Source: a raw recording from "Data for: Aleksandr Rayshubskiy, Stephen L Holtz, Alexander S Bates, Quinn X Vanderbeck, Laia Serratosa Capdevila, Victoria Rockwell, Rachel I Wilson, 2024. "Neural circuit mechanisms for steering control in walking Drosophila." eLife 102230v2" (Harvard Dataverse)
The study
It concerns neural circuits for steering in walking Drosophila. This part of the deposit is volumetric two-photon imaging of the central complex in living flies, inferred to be tethered on a ball: 177 trials from four experimental and four control flies.

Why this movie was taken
It is one trial of that collection, not chosen for what it shows. Inferred from file labels: GCaMP6f in E-PG compass neurons, P2X2 (ATP-gated channel) in P-EN1 neurons, and pump puffs, presumably ATP, meant to activate P-EN1; controls lack the P-EN1 driver. Top: green is channel 1 (inferred GCaMP6f), magenta the red detector (source unknown). Bottom: green dF/F of the same field, black-red-yellow-white for 0 to 2.1; F is each pixel's 20th percentile. 250 frames, 0.2421 s each, 0 to 60.5 s. Inferred puffs at 20.7, 35.1, 45.2 and 56.1 s; substance, dose and site unrecorded. Each frame averages 3 volumes of 16 planes (nominal 5 µm step), so depths overlap. Smoothed, no motion correction: brain movement can also change dF/F. Neuropil, orientation and scale are unknown; walking is not shown.

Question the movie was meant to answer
Does the green signal change over the trial, where, and is any change related in time to the puffs?

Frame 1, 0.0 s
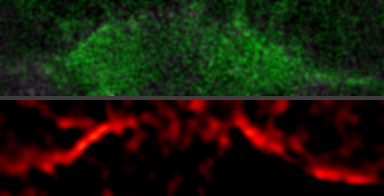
E-PG compass neurons hold the fly's sense of heading. From work in other flies, their dendrites in the ellipsoid body carry a single bump of activity, which their axons copy to both halves of the protocerebral bridge. P-EN1 neurons receive that heading signal in the bridge along with turning signals, and project back to the ellipsoid body one step over, so that they push the bump around as the fly turns. Here GCaMP6f should report E-PG calcium, while P2X2, a cation channel opened by ATP, should let a puff depolarise P-EN1 cells directly. The experiment asks whether driving P-EN1 raises or relocates E-PG activity.

No puff is due until 20.7 s, so this is the resting circuit. E-PG processes give dim, diffuse GCaMP6f fluorescence in two broad lobes, possibly the two sides of the bridge, though the neuropil is not identified. Neither lobe contains a convincing bump: their interiors sit near or below baseline in dF/F. The raised signal instead forms narrow bands along the lobes' sloping upper borders and the thin lateral extension on one side. Such edge-hugging bands on both sides probably mean that the brain lies slightly displaced from its usual position, rather than that E-PG cells are active there.

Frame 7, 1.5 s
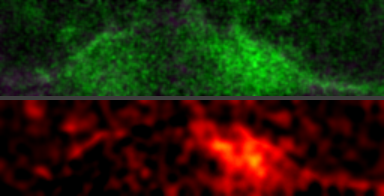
E-PG neurons on one side become active without any puff, which is still 19 s away. The lobe that bears the thin lateral extension keeps a quiet interior until about 0.7 s, begins to rise around 1.0 s, and by 1.2 to 1.5 s its whole interior is above baseline in dF/F and clearly brighter in raw GCaMP6f. The opposite lobe stays near baseline. A climb over about half a second suits calcium entering as the cells fire, since GCaMP6f responds within that time.

The border bands fade on both sides meanwhile, so the brain is probably settling back toward its usual position, but that alone would hardly brighten just one lobe's interior. The likeliest cause is ongoing heading activity arriving here, perhaps as the fly turns, though walking is not shown. A bridge bump should appear in both halves, so this one-sided rise weakens my earlier suggestion that the lobes are the bridge's two sides; opposite parts of the ellipsoid body would fit better.

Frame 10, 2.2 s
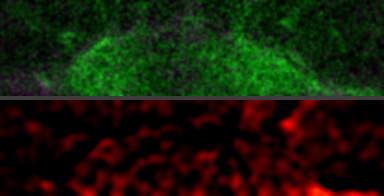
The E-PG cells in the active lobe quickly fall silent again, ending an episode that lasted about a second, still long before any puff. Their calcium holds through 1.7 s, when the strongest dF/F lies slightly farther lateral and toward the cropped edge of the field. It then falls by more than half by 1.9 s and is near baseline at 2.2 s, with the raw GCaMP6f dimming too. A drop this steep suits firing that stopped abruptly, with calcium then being cleared.

The heading bump normally persists, so the activity probably moved to E-PG processes outside the field, though it may simply have weakened. The opposite lobe shows no clear gain, so a handover to it is not seen. The band left along the lateral extension probably reflects brain movement, because that process has itself shifted toward the field edge, and movement may also have steepened the fall. Spontaneous swings this large mean that a single rise after a puff would be weak evidence for P-EN1 drive.

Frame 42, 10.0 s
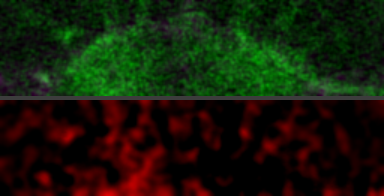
E-PG activity returns to the lobe bearing the lateral extension, and this time it may shift across to the other lobe, still without a puff. After quiet spells at 3.4 and 4.9 s, this lobe's interior begins to rise near 5.8 s, is clearly active at 6.1 s and peaks at 6.3 s, in raw GCaMP6f as well as dF/F. The brain is also displaced then: the lobe borders and lateral extension have moved toward the cropped edge. The interior rise remains when that displacement is allowed for, so it is mainly calcium.

By 7.3 s the lobes are back in place, yet a rise about half as strong remains nearer the midline. It fades by 8.0 s and comes back in brief medial patches at 8.5 and 9.2 s. At 10.0 s this lobe's interior is below baseline while the medial part of the opposite lobe is weakly raised. That order would suit a heading bump rotating through the ellipsoid body, with ring inhibition silencing the cells it leaves. The opposite rise is only about twice the flicker, however, so a handover is only suggested.

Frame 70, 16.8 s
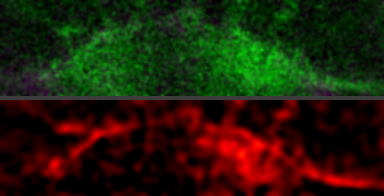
E-PG activity now favours one lobe at a time, which strengthens the handover suggested at 10.0 s. From 11.2 to 13.6 s the lobe opposite the lateral extension is moderately raised, at first mostly in its medial and basal part, while the interior of the extension-bearing lobe lies at or below baseline. The raised side fades into flicker by 14.6 s, when neither lobe stands out, so the bump has probably weakened or moved beyond the cropped edge.

By 15.6 s the E-PG processes of the extension-bearing lobe are strongly active, in raw GCaMP6f as well as dF/F. Their activity drops to about half by 16.3 s, then recovers at 16.8 s, while the opposite interior is quiet. Border bands at 11.2 and 16.3 to 16.8 s indicate brain displacement, but they are nearly absent at 15.6 s, so this rise is mainly calcium. Such alternation suits one bump sharpened by ring inhibition. It begins about 5 s before the first puff, so P-EN1 stimulation cannot explain it.

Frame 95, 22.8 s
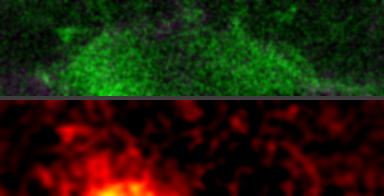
E-PG activity leaves the extension-bearing lobe for the basal midline immediately after the first puff, and then moves on into the opposite lobe. The extension-bearing lobe drops to baseline at 17.7 s. It recovers partly at 18.7 s, when strong border bands also show brain displacement, and by 19.7 to 19.9 s its interior carries the strongest signal so far, in raw GCaMP6f and dF/F. That peak precedes the 20.7 s puff, so P-EN1 stimulation did not cause it.

The bump sags by about a third before the puff but is still strong at 20.7 s. In the next frame, 20.9 s, it weakens as a band lights up basally at the midline, at the cropped edge; by 21.1 s the lobe is near baseline and midline raw GCaMP6f is almost twice its usual level. The brain is nearly still, so this is calcium. The base of the opposite lobe follows at 22.4 s and is intensely active by 22.8 s. P-EN activation excites E-PG cells in other work (PMC5440168), so ATP-driven P-EN1 cells could have set up a bump at the midline while ring inhibition silenced the old one. One puff could still coincide by chance with a spontaneous move.

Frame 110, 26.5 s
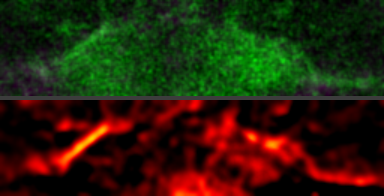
E-PG activity fills the lobe opposite the extension, stays strong for about two seconds, then leaves it. From its basal start at 22.8 s, the signal spreads up through the interior, peaks near 23.8 s and remains strong at 24.8 s, in raw GCaMP6f as well as dF/F. The rise remains when brain displacement is allowed for, so this is mainly calcium. The extension-bearing lobe stays silent, as expected if ring inhibition permits only one bump. The active cells then quieten quickly, dimming by 25.3 s and nearing baseline at 25.8 s, around a brief sideways displacement of the brain.

By 26.5 s the extension-bearing lobe brightens moderately, with a basal patch at the same midline site that lit up after the puff. Strong bands on both lobes show that the brain is displaced, but both rises outlast a correction for that movement. No new puff preceded this return, so E-PG cells at the midline site can also become active on their own. Any P-EN1 push at 20.7 s therefore left no lasting shift, and this return probably reflects ordinary heading changes, although the outward crossing began with the puff.

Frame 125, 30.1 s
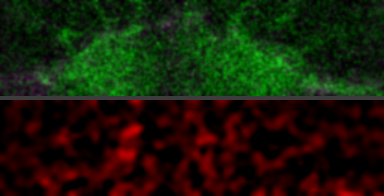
E-PG activity does settle in the extension-bearing lobe, but for little more than a second. At 27.2 s the basal midline patch has gone and this lobe's interior is near baseline, leaving mostly border bands, so the return at 26.5 s was a brief event with a gap after it. The interior then rises from 27.7 s and peaks at 28.7 s, extending toward the midline and about as strong as the first spontaneous episode at 1.7 s. Raw GCaMP6f brightens too while the border bands are weak, so this is mainly calcium. It falls by more than half by 28.9 s and is gone by 29.2 s.

A faint basal rise at the midline and in the opposite lobe at 29.4 s is brief, and at 30.1 s neither lobe holds a convincing bump. The bump has probably weakened or moved outside the field. This episode began 7 s after the first puff and well before the next, so it looks like ordinary heading activity rather than a direct P-EN1 response.

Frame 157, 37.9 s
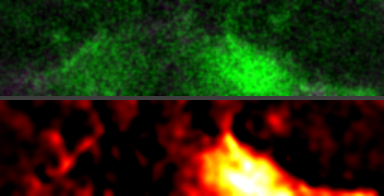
E-PG cells at the basal midline light up right after the second puff, and the activity then moves into the extension-bearing lobe, where it becomes intense. Before the puff the circuit shows only a moderate rise in the extension-bearing lobe at 31.8 to 32.1 s and a faint one at the base of the opposite lobe at 32.8 to 34.0 s. Both are gone by 35.2 s, around the 35.1 s puff. By 35.5 s a patch appears basally at the midline; it strengthens to 36.2 s, with raw GCaMP6f about 1.7 times its usual level, and fades from 36.7 s. The brain hardly moves, so this is calcium.

The base of the extension-bearing lobe rises at 37.2 s as the midline dims, and by 37.9 s its interior is near the top of the dF/F range and more than twice as bright as usual in raw GCaMP6f. The brain shifts sideways then, but too little to explain this. The opposite lobe dims, as ring inhibition predicts. Both puffs so far were followed within half a second by signal at the same midline site, then by strong activity in one lobe, though not the same one. ATP driving P-EN1 cells to recruit E-PG cells there fits well; the later route may depend on turning.

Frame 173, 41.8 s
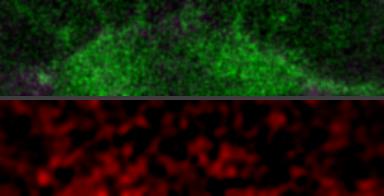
The E-PG cells of the extension-bearing lobe fall silent in place, ending the episode that followed the second puff. Their calcium peaks at 38.1 s, is still strong at 38.6 s, less than half its peak at 39.1 s, faint at 39.8 s and near baseline at 40.1 s, with raw GCaMP6f dimming alongside. Border bands until 39.1 s mark brain movement, but the fall is much the same when that movement is allowed for. A loss over about one and a half seconds suits firing that dwindled, followed by calcium clearance.

The opposite lobe does not take over: the faint rise at its base at 41.8 s is near flicker, as is a weak flare in the extension-bearing lobe at 40.6 to 40.8 s. The bump has therefore weakened or left the field, with no handover seen here. Strong activity after both puffs was gone within about 5 s, which would fit a brief ATP drive that ends as ATP clears or P2X2 desensitises. Unprompted episodes were similarly short, however, so duration does not separate the two explanations. Both lobes are now quiet, with the next puff due at 45.2 s.

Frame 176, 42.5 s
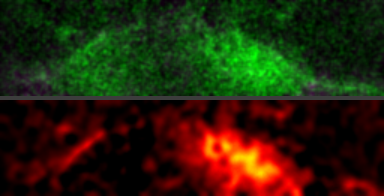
E-PG cells of the extension-bearing lobe switch on abruptly, about 7 s after the second puff and nearly 3 s before the third. Both lobes are still quiet at 42.3 s. One frame later, at 42.5 s, dF/F is high across most of this lobe's interior and raw GCaMP6f is clearly brighter. GCaMP6f can rise this fast when many cells start firing together. A thin border band on the opposite lobe shows slight brain displacement, but that would hardly brighten one whole interior.

No signal is seen sweeping in from the midline or the lateral side, unlike the moves that followed the first two puffs. The bump probably jumped here, re-formed in place or travelled too fast to resolve. The opposite interior dims slightly, in keeping with ring inhibition. This strong rise has neither a recent puff nor the basal midline precursor, so it is probably ordinary heading activity. It shows that a burst in this lobe is not by itself a sign of P-EN1 drive; the midline signal is the better one.

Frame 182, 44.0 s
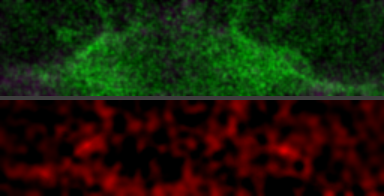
The E-PG cells of the extension-bearing lobe fire only a brief burst, which ends before the third puff. Their calcium peaks at 42.8 s near the top of the dF/F range, as the signal concentrates in the lobe's centre and base. It falls to roughly half by 43.2 s, is faint by 43.7 s and reaches baseline at 44.0 s, with raw GCaMP6f dimming alongside. This decay is nearly as fast as GCaMP6f itself usually allows, so firing probably stopped soon after the peak. Bands on the opposite border and along the extension until about 43.0 s show slight brain displacement, too little to explain the burst.

The signal fades in place, lingering basally, and the opposite lobe does not take over; the bump has collapsed or left the field. This burst, 7 to 8 s after the second puff, reaches about two thirds of the 37.9 s episode across the lobe, so amplitude alone cannot identify a P-EN1 response. Both lobes are now quiet, a cleaner starting point for the 45.2 s puff.

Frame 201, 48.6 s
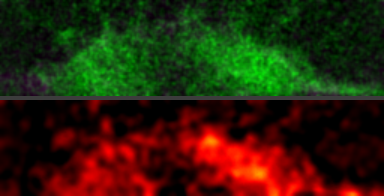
E-PG neurons respond strongly within half a second of the third puff, and the activity then travels. Both lobes are quiet at 44.7 s, and at 45.4 s, the first frame after the 45.2 s puff, a weak rise spreads along the base from the opposite lobe to the midline. By 45.7 s the basal midline is strongly active, and from 45.9 to 47.1 s it saturates dF/F, with raw GCaMP6f there more than three times its usual level at 46.4 s. A sharp arc along the lateral border of the extension-bearing lobe brightens from 45.7 s, slightly behind the midline, and saturates by 46.2 s. The basal activity reaches toward that arc at 47.1 s and fills the lobe's base and lower interior by 47.9 s. By 48.6 s the arc is gone and a weaker signal spans the interior.

Brain displacement shows on both borders at 45.9 to 46.2 s, but the midline and arc stay bright after the brain has settled, so they are calcium in E-PG processes. The same midline site has now lit up within half a second of all three puffs, which makes chance unlikely and fits P-EN1 cells recruiting E-PG cells there. The bump then drifts laterally. The opposite lobe's brief rise at 48.6 s fits a single bump less well.

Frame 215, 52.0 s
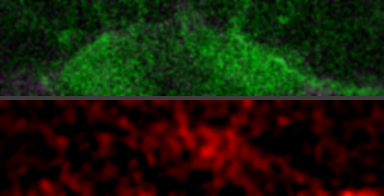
E-PG activity regroups into one strong bump in the extension-bearing lobe, then fades there well before the fourth puff. At 48.6 s both lobes are moderately raised, but by 49.1 s this lobe has climbed while the opposite one has dropped. The two-lobed state lasted only about two frames, and the competition fits ring inhibition restoring a single bump. Activity peaks in the medial and central part of the lobe at 49.8 s, saturating dF/F, and is centred slightly more laterally at 50.3 s. Raw GCaMP6f is brighter too and border bands are weak, so this is mainly calcium.

The signal falls by half at 50.8 s, flares again medially at 51.3 s and is weak by 51.8 s; at 52.0 s only a faint medial signal remains. No handover is seen. E-PG activity was thus continuous for more than 6 s after the third puff, from the midline into this lobe, and is the longest episode so far. Lingering ATP drive could explain this, but the late peak, over 4 s after the puff, could equally be recurrent or ordinary heading activity.

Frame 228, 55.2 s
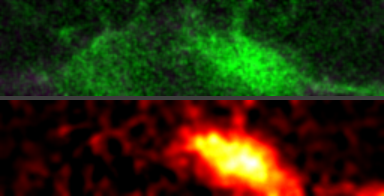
E-PG neurons of the extension-bearing lobe fire strongly again, about 9 s after the third puff and nearly 2 s before the fourth, so neither puff readily explains this. First, E-PG processes in the lobe's upper medial part brighten moderately at 52.5 s, with a weaker rise in the medial part of the opposite lobe. Only weak medial patches remain from 53.0 to 54.2 s.

Calcium then jumps within one frame, between 54.2 and 54.4 s, across the lobe from its medial end to its base, much like the onset at 42.5 s and without a basal midline signal. By 55.2 s it saturates dF/F from the medial end to the lower lateral interior. Raw GCaMP6f doubles too, while movement shows mainly along the extension. The opposite lobe dims, as ring inhibition predicts. The bump probably re-formed through recurrent excitation or heading input, perhaps from the weak medial activity that lingered. The fourth puff will meet an already active circuit, so any further rise in this lobe will be hard to attribute to P-EN1.

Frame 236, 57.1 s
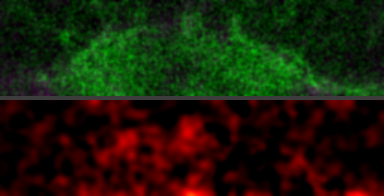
The E-PG bump in the extension-bearing lobe shifts medially in the first frame after the fourth puff, then collapses. It peaks at 55.4 s and has already declined by about a quarter at 56.1 s. At 56.4 s, about 0.3 s after the puff, dF/F saturates again in the lobe's medial part while its lateral part weakens, and this medial peak persists at 56.6 s. By 56.9 s only a weaker upper medial signal remains, and at 57.1 s the lobe's interior is near baseline, with raw GCaMP6f dimmed too. The brain barely moves, so the fall is real.

As the bump collapses, the basal midline rises weakly, from about 56.6 s to a maximum at 56.9 s, and the base of the opposite lobe is briefly raised. This is the site and delay seen after the other three puffs, but the signal is much smaller, little above ordinary fluctuations. ATP-driven P-EN1 cells could have pulled the bump medially and then replaced it, with ring inhibition silencing the old bump. Alternatively, a bump already in decline simply ended. The standing bump makes this puff the hardest to read.

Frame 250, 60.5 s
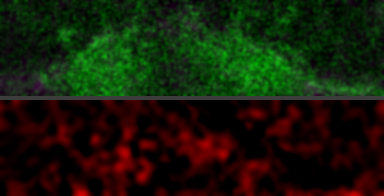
E-PG activity reappears in the lobe opposite the extension about 2 s after the fourth puff, but only moderately and briefly. The basal midline patch is gone by 57.6 s, when both lobes are near flicker, so no continuous handover is seen. From 57.8 to 58.6 s the opposite lobe's base and lower interior are raised, and at 59.3 s its base is again raised, with raw GCaMP6f slightly brighter. Between these, at 58.8 s, sharp bands along its border and the strands above show a sideways brain displacement, but the rise remains when that is allowed for. The signal fades by 59.8 s, and the trial ends with only weak medial patches. The extension-bearing lobe stays quiet throughout, as ring inhibition would allow.

Basal midline signal thus followed every puff within about a second, starting in under half a second after the first three and weakest after the fourth, consistent with P-EN1 recruiting E-PG cells there. What came next differed in side, strength and delay, and equally strong lobe bursts arose without a recent puff. The reliable response is therefore the resetting of activity to one site, not the lobe bursts; driverless controls and walking data are needed to pin its cause.

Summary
E-PG compass neurons normally hold one heading bump, sustained by recurrent excitation and sharpened by ring inhibition; P-EN cells excite E-PG cells and help move the bump as the fly turns (known from other work, PMC5440168). Here E-PG calcium came in episodes of about one to six seconds, usually in one of two lobes. The extension-bearing lobe was active before any puff, at 1.2 to 1.7, 6.1 to 6.6, 15.6 to 17.0 and 19.2 to 20.7 s. Right after the first puff (20.7 s) activity left it for the basal midline, and the opposite lobe was strongly active from 22.8 to 24.8 s. After the second (35.1 s), midline signal from 35.5 s moved into the extension-bearing lobe, which peaked at 38.1 s; another burst came at 42.5 to 43.2 s. After the third (45.2 s), intense midline activity spread laterally, both lobes were briefly raised at 48.6 s, and one bump regrouped at 49.8 s. A bump that switched on at 54.4 s met the fourth puff (56.1 s), shifted medially and collapsed by 57.1 s; the opposite lobe rose moderately from 57.8 to 59.3 s. Both were nearly quiet by 60.5 s.

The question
Yes, in part. E-PG GCaMP6f clearly changes, mainly in the two lobe interiors and at the basal midline; these rises remain when brain movement is allowed for, whereas the border bands, as at 0.0 s, are displacement. The midline signal is tied to the puffs: it began in the first or second frame after each of the first three (20.9, 35.5 and 45.4 s) and rose weakly at 56.6 to 56.9 s after the fourth. Randomly chosen times rarely give so consistent a rise (fewer than 1 in 100 draws). In another trial of this fly the same site lit up after all five puffs, and a bump standing in the extension-bearing lobe was silenced each time. In one driverless control trial, seven puffs gave no consistent change. That supports P-EN1 drive resetting the bump to one site. Limits remain: a similar, smaller patch at 26.5 s followed no new puff, and strong lobe bursts at 19.9, 42.5 and 54.4 s began without a recent one. Only one control fly with puffs was compared, and the substance, dose and site are unrecorded. P-EN1 causation is likely but not proved by this trial.

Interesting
1. The puff sets where activity starts, but not where it goes: from the midline it moved to the opposite lobe after the first puff and to the extension-bearing lobe after the second and third. Turning after the puff may choose the route. The starting site is fairly certain, the explanation a guess. Walking data would decide.

2. E-PG cells sometimes switched on without a visible approach: the extension-bearing lobe rose within one frame at 42.5 and 54.4 s. The bump may jump or re-form, rather than always rotate continuously. Similarly, activity often vanished from both lobes (29.9 to 30.1, 44.0 s). Confidence is moderate for the onsets and low for the cause, because the field is cropped and depths overlap. Faster imaging of the complete ring could test this.

3. Both lobes were raised together at 48.6 to 48.9 s before one dominated by 49.1 s. Two patches may briefly have competed after the puff-driven bump until inhibition restored a single one. The shared rise is clear but lasts only two frames; the mechanism is a guess. Repeated puffs with ring-neuron inhibition reduced would test it.

